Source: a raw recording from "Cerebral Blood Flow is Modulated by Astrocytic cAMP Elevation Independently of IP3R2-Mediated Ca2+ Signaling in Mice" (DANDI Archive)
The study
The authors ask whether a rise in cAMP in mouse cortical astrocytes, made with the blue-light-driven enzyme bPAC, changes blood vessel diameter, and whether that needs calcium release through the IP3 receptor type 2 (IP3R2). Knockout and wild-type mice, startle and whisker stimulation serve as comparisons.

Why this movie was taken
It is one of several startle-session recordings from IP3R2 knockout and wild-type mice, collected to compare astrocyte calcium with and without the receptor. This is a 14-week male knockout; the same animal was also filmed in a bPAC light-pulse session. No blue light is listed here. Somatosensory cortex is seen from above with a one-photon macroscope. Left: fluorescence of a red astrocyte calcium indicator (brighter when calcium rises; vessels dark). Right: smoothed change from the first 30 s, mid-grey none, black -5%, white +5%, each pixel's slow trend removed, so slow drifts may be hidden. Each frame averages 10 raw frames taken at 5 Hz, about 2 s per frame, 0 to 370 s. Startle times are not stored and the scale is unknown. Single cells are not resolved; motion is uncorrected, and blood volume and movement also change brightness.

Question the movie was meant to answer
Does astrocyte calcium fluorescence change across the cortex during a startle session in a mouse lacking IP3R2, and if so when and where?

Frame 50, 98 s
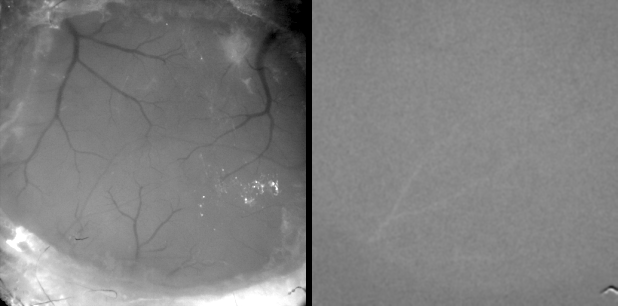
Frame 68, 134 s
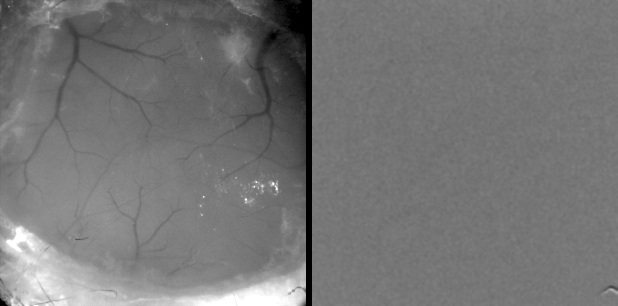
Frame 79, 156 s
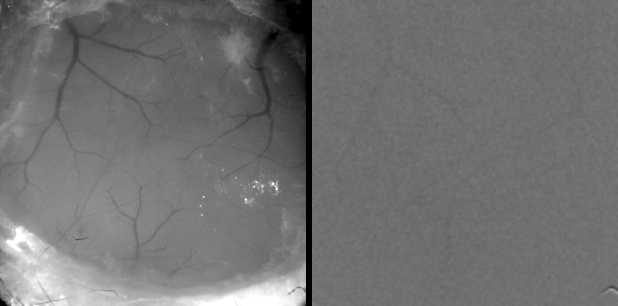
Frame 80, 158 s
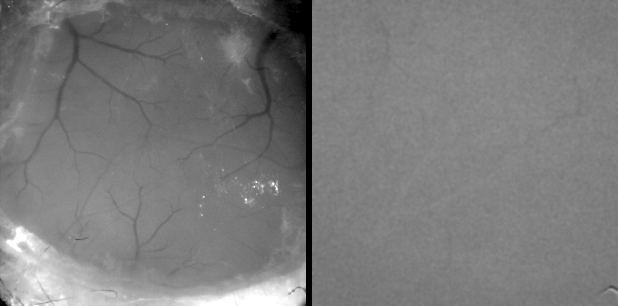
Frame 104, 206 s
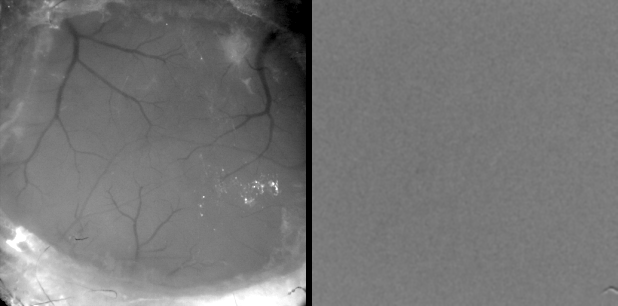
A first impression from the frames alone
A diffuse cortical brightening recurs every 60 s in a mouse lacking IP3R2. The frames show five abrupt, focus-free steps of about 0.6 to 0.85% within 2 s, with a weaker change at 38 s on the same rhythm. The last one came when predicted. A timed startle is the likely trigger. The main astrocyte calcium release channel is absent, so a repeatable response in this channel needs another source: less absorbing blood, brain movement, or calcium through an IP3R2-independent route. The weaker rim response argues against illumination alone. At this size a vascular origin is more likely than calcium. The new point is that a receptor-independent, startle-timed signal could be mistaken for, or hide, residual astrocyte calcium.

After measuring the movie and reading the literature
Timed brain brightening comes with vessel changes
In mice filmed during a startle session, four of five (three lacking the main astrocyte calcium release receptor and one with it) brightened across the cortex by about 0.4 to 0.7% on a shared 60-second beat, often with changes in visible vessels, so blood is a likely but untested contributor beside calcium.

What could not be tested comes first: there is no reflectance channel, inert dye, stimulus log or no-startle control, so the cause of the signal is inferred.

The timing is real. In this mouse without IP3R2 the five largest 2 s rises fall at 98, 158, 218, 278 and 338 s, and 0 of 128 off-grid frames match the median grid jump. The event at 38 s is not convincing, so 5 of 6 grid times respond. The shape is a jump, a partial fall, then about +0.4% for some 20 s. The bottom rim changes less.

The same beat appears clearly in three of four other startle movies, two knockouts and one wild type. The second wild type barely responds, and its one-frame steps peak at another phase. Over five mice, 18 of 30 grid times show a jump of 0.3% or more. The slow part is less reliable than the jump. Three knockouts and two wild types cannot test genotype, but the knockouts are not visibly smaller.

Blood vessels change near the event in four of five movies, though not alike. Large dark vessels darken two seconds later in this mouse and another knockout, brighten at four seconds in the third, and darken at once in the weak wild type; the responding wild type shows no clear change. Thus the vessel change and the diffuse jump do not go together across mice. Thin branching lines brighten with the jump in four mean maps, but only in this mouse and WT083 by clearly more than stray light would give, and the resting image does not identify them as arteries.

The display cannot easily produce this. A smooth fitted trend makes no 2 s jumps. Averaging ten frames does hide onset order within 2 s, fast movement and true spike height; a change in focus could add to the spike, and a light leak could in KO105.

Published work makes a blood share ordinary: inert GFP in mouse cortex rises about 1% at locomotion onset and behaves similarly in widefield (PMC12119086). Residual calcium persists in IP3R2 knockouts (PMC12293227), so a calcium share stays possible. I hold a blood component at 80% and blood as the main source at 55%.

The first reader was right on timing and size; the suggestion of a vascular origin is reasonable but unproved. The warning that such a signal may mimic or hide calcium is already known. New is only its size and timing in these recordings. The source paper was not available, only its record. The stimulus log, 5 Hz data with vessel diameters, and a calcium-insensitive red dye would decide.

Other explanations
1. Astrocyte (or endfoot) calcium by another route. For: calcium indicator; cortex above rim; dark vessels do not explain the lag-0 jump in any movie; residual IP3R2-independent events are published (PMC12293227). Against: knockouts not visibly smaller (0.65, 0.73, 0.38 vs 0.14, 0.47%; only 3 vs 2 mice, no genotype test possible); return within one 2 s frame in KO105; vessel changes in 4 of 5. About 20% as main source; a share cannot be excluded. 2. Axial brain movement. For: startle moves animals; sharp one-frame spike in KO088 and KO105. Against: no in-plane shift above about 0.02 px in 2 s averages, several-second tail in four movies. Axial motion not testable here. About 12%, mainly for the spike. 3. Light leak or lamp step. For: one-frame spike at fixed phase; nearly even counts in KO105 (19.5-22.8); lines in KO105 and KO115 close to the added-light prediction. Against: uneven counts in KO088; cortex above rim in five of five movies on average; sizes vary from -0.12 to +1.18%. About 10%. 4. Chance: under 2% (0 of 128 off-grid frames as large in four of five movies).

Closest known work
Nearest, PMC12119086 (opened): inert GFP in mouse cortex rises about 1% at locomotion onset, vessels contract or dilate, widefield responses are similar, attributed to haemodynamic occlusion. Same: sub-percent to 1%, behaviour-locked, vessel-linked. Differs: green neuronal label, locomotion and visual stimuli, no IP3R2 knockout. Left as new: size and 60 s timing of such a signal in red astrocyte-indicator startle recordings of both genotypes. PMC12293227 (opened): two-photon astrocyte calcium in awake IP3R2 knockouts is strongly reduced, not abolished; differs: cellular, locomotion. It cites Srinivasan et al. 2015 on startle in Ip3r2 knockouts, the most relevant title, not found to open. PMC3681769 (passages): blood flow responses to basal forebrain and whisker stimulation similar in IP3R2 knockout and wild type; differs: laser Doppler, no startle. PMC6981284 (passages) and PMC9352348 (passages): air-puff startle and astrocyte calcium; neither on IP3R2 knockouts in the passages read. PMC11209646 (not opened, abstract): haemodynamic signals follow arousal.

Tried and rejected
In-plane motion (rejected). Even light or gain change (rejected for KO088; not for the spike in KO105). Chance. Duplicates, saturation. Knockout-only response (rejected: WT083). Came out against or weak: one-frame step in WT073 peaks at phase 58 s, not 38 s; its 6-20 s level p=0.16; 6-20 s level ranks only 6th of 30 phases in KO105 and 4th in WT083; KO115 event at 158 s is negative (-0.12%); frame-by-frame pattern matching also picks off-grid frames, above all in WT083; early-bright pixels overlap only 1-12% between halves and are not clearly resting dark ridges except weakly in KO105 and KO115. In WT073 the early-bright excess (p=0.0045) has chance-level pixel overlap and no visible lines, so it is not counted. My first report said the thin lines beat added light in general; a check narrows this to KO088 and WT083. A search for startle-evoked arteriole constriction gave nothing close.

